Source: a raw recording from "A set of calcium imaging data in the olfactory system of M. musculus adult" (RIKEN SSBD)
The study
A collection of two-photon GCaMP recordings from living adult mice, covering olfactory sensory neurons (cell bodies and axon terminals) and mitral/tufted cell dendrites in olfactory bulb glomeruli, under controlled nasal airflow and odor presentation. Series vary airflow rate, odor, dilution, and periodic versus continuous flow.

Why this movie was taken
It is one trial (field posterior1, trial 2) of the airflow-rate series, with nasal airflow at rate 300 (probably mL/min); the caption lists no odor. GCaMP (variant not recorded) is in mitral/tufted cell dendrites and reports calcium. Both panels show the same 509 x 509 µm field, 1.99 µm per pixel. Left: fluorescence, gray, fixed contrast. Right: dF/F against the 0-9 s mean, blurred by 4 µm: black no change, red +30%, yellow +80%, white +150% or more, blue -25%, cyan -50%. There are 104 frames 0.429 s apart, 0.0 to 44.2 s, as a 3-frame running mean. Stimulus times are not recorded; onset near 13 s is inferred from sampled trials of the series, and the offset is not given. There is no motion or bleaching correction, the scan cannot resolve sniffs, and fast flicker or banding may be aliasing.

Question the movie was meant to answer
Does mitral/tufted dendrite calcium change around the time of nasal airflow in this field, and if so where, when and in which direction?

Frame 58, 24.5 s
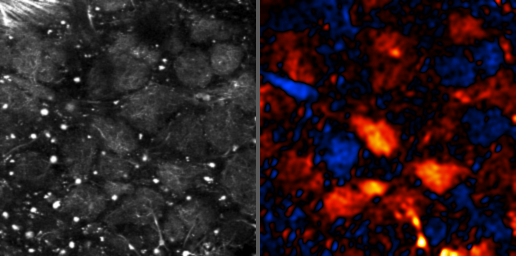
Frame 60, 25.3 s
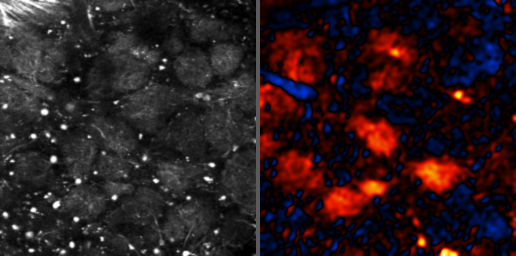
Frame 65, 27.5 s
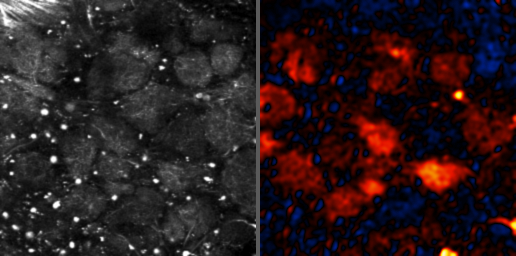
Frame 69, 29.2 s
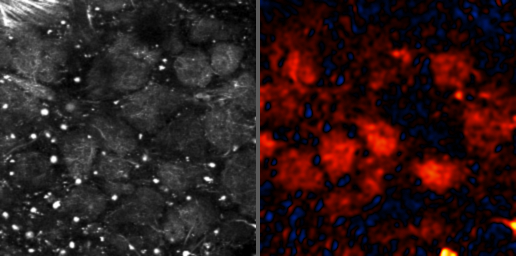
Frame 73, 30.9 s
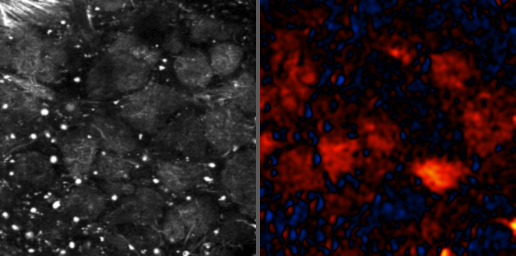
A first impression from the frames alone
The late activity map is close to the inverse of the airflow map. Seen: during 14.6-23 s, the left-of-centre and left-edge tufts and the inner upper-right and right-hand glomeruli are suppressed, near their means or only briefly excited. After the shared drop these same units carry most of the weak calcium gains (about 10-29%), while the most strongly driven glomeruli sit at or slightly below their means. The left-of-centre gains also exceed that glomerulus's swings of about 5% before airflow. Known: relief from inhibition can cause rebound, and mitral/tufted activity can persist without sensory input. Inference: airflow may redistribute network activity for 20 s or more, toward glomeruli whose sisters were inhibited and away from adapted ones. The long-lasting glomerulus and, for a few seconds, the slanted one are exceptions. Bleaching or drift could mimic part of the deficit in driven tufts.

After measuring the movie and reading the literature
Glomeruli not driven by airflow brighten afterwards
In one mouse olfactory-bulb recording, 6 of 8 measured glomerular regions that nasal airflow had dimmed or not kept active were brighter than before during the last 15 seconds, against 4 of 17 that airflow had driven strongly; whether the end of airflow caused this could not be tested, because there is one trial and no recorded stimulus times.

The tests that would settle the cause could not be run: no repeat, no-flow or other-rate trial was available, and stimulus times are not recorded. What follows is one trial.

Nasal airflow at rate 300 excites most mitral/tufted glomeruli from about 13 s, while several dim or return quickly to baseline. The first reader proposed that after the common drop near 24 s the map is nearly turned inside out.

The description holds for the named units. In 25 ROIs, mean signal at 29-44 s exceeds 3 baseline SD in 6 of 8 undriven ROIs and in 4 of 17 driven ones. The six rise at 24.0-28.7 s. Left-of-centre goes from -13.5% to a peak of +26%; the others peak at 11-17%. They cover 30% of ROI area but carry 65% of positive late signal, though only 33% at 24.5-29 s.

"Inverse" is too strong. The rank correlation is -0.42 (bootstrap -0.76 to -0.01), absent at 24.5-29 s and absent within either group. With location and variability partialled out p is 0.15. The largest late gain (+18.5%) belongs to a driven glomerulus. Driven tufts end 0-3% low, close to the 2% loss of bright puncta, so adaptation is not shown.

Could processing produce it? A 3-frame average cannot make 15 s plateaus (inference). The gain survives a different baseline (rho -0.44) and absolute gray change (-0.45); simulated drift and blur give at most 0.7% in the six. Subtracting the surround weakens it (rho -0.35, p 0.09; groups p 0.013) and removes the left-edge gain, so spill from neighbours may contribute.

The best reading is an off-response (about 0.5), with airflow end near 23.5 s inferred. Rebound from inhibition can cover at most four of the six, since quiet right and inner pair were not suppressed on average, and suppression depth does not predict gain (rho -0.12). It could arise in the bulb or be inherited from sensory neurons, as M/T suppression largely follows glutamate input (PMC8059884). Spontaneous or state-driven activity is a serious rival (about 0.25): left-of-centre already swung 11% before airflow.

The nearest paper I opened, PMC3578271, reports OFF responses in 2% of responding glomerular regions and rebound in 4 of 7 odor-inhibited juxtaglomerular neurons. What is left as new is the airflow-only setting, the mitral/tufted glomerular pattern and its 10-20 s length. The probable source, Iwata et al. 2017, could not be opened. I call it a new case of a known kind, unreplicated.

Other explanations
1) Input-level off-response: sensory neurons rebound and dendrites follow. For: suppressive M/T calcium is usually matched by suppressed glutamate input (PMC8059884). Against: nothing direct; no input recording. A sub-case of the best reading, about 0.3 of it; not separable here from bulbar inhibition.
2) Spontaneous or state-dependent activity (arousal, breathing, centrifugal change). For: left-of-centre and long-lasting ROIs fluctuate most among those with large late gains (SD 3.1, 2.3%); variability goes with low drive (rho -0.56); one trial. Against: variability does not predict late gain (rho 0.26, p 0.20; undriven only 0.24, p 0.57); rises cluster in 24-29 s; upper-left and both left-edge ROIs had baseline SD about 1%, yet peaked at 11-17%. About 0.25.
3) Graded redistribution away from adapted tufts (the reader's inference). For: rho -0.42. Against: absent within groups and at 24.5-29 s; the deficit is 0-3%. About 0.07.
4) Optics and processing: drift, focus, bleaching, blood, neuropil spill. Shift/blur simulation <=0.7% in the six; bleaching cannot give gains; spill may account for the left-edge gain (-0.1% after surround subtraction) and part of quiet right. About 0.08 for the gains as a set, about 0.5 for the 1-3% deficits.
5) Unrecorded second stimulus or passive airflow after 24 s: cannot be excluded. About 0.1.

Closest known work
NEAREST OPENED: PMC3578271 (opened, passages; juxtaglomerular neurons, mouse, odor). 2% of 91 responding glomerular regions had OFF and 11% INHIBITED responses; in 4 of 7 inhibited neurons the end of odor caused rebound above the pre-stimulus rate. Same: inhibition then rebound at offset. Differs: odor, mostly juxtaglomerular cells; no 10-20 s M/T glomerular pattern found in the passages read. Left as new: only the airflow-alone setting, the M/T glomerular pattern and its length, in one trial.
PMC8059884 (opened, passages): suppressive M/T calcium in awake mice largely mirrored by glutamate; some glutamate increases return slowly after odor offset, like the slow-decay units here. Cites Balu & Strowbridge 2007 on rebound discharge (not opened). Differs: odor; no rebound map found in the passages.
PMC3027679 (opened, passages): deodorized airflow changed firing in 12 of 45 rat M/T cells. Same: airflow alone. Differs: units; no post-airflow map found.
PMC13116878 (opened, passages): glomerulus-specific basal activity partly set by airflow; says that in Iwata 2017 airflow-responsive mitral dendrites projected to 80% of glomeruli. Differs: steady state, not offset.
PMC3610170 (opened, passages): odor offset can give apparent responses through sniff bursts in awake mice; supports rival 2.
PMC7335155 and PMC11908152: opened; nothing on rebound found with the words searched.
Patterson 2013 (odor afterimage): searched, not found; a lead only.

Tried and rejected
Rejected: graded inverse relation (within-group rho +0.08 and -0.12); inverse map at 24.5-29 s (rho -0.06); drift or blur (<=0.7% in the six); duplicate frames and heavy clipping; choice of 0-9 s baseline (9-13 s gives rho -0.44); dF/F scaling (absolute gray change rho -0.45); baseline variability as predictor (rho 0.26); one ROI or its placement (leave-one-out -0.36 to -0.55, jitter -0.37 to -0.47).
Went against my reading: partial correlation p 0.15; surround-subtracted rho p 0.09 with left edge to -0.1%; superpixels p 0.05 and 0.10 in 2 of 6 segmentations; 4 of 17 driven ROIs above 3 SD; using largest 11-frame late block (>3x own pre-airflow block and >5%) the split is 7/8 vs 7/17, because slow decay in driven units counts too; suppression depth does not predict gain; 2 of 6 named were not suppressed.
Limits: ROIs were drawn with the late map visible (tiles and superpixels are not); neighbouring glomeruli are not independent, so p values are optimistic; first superpixel script failed in a check and was rerun in a check.

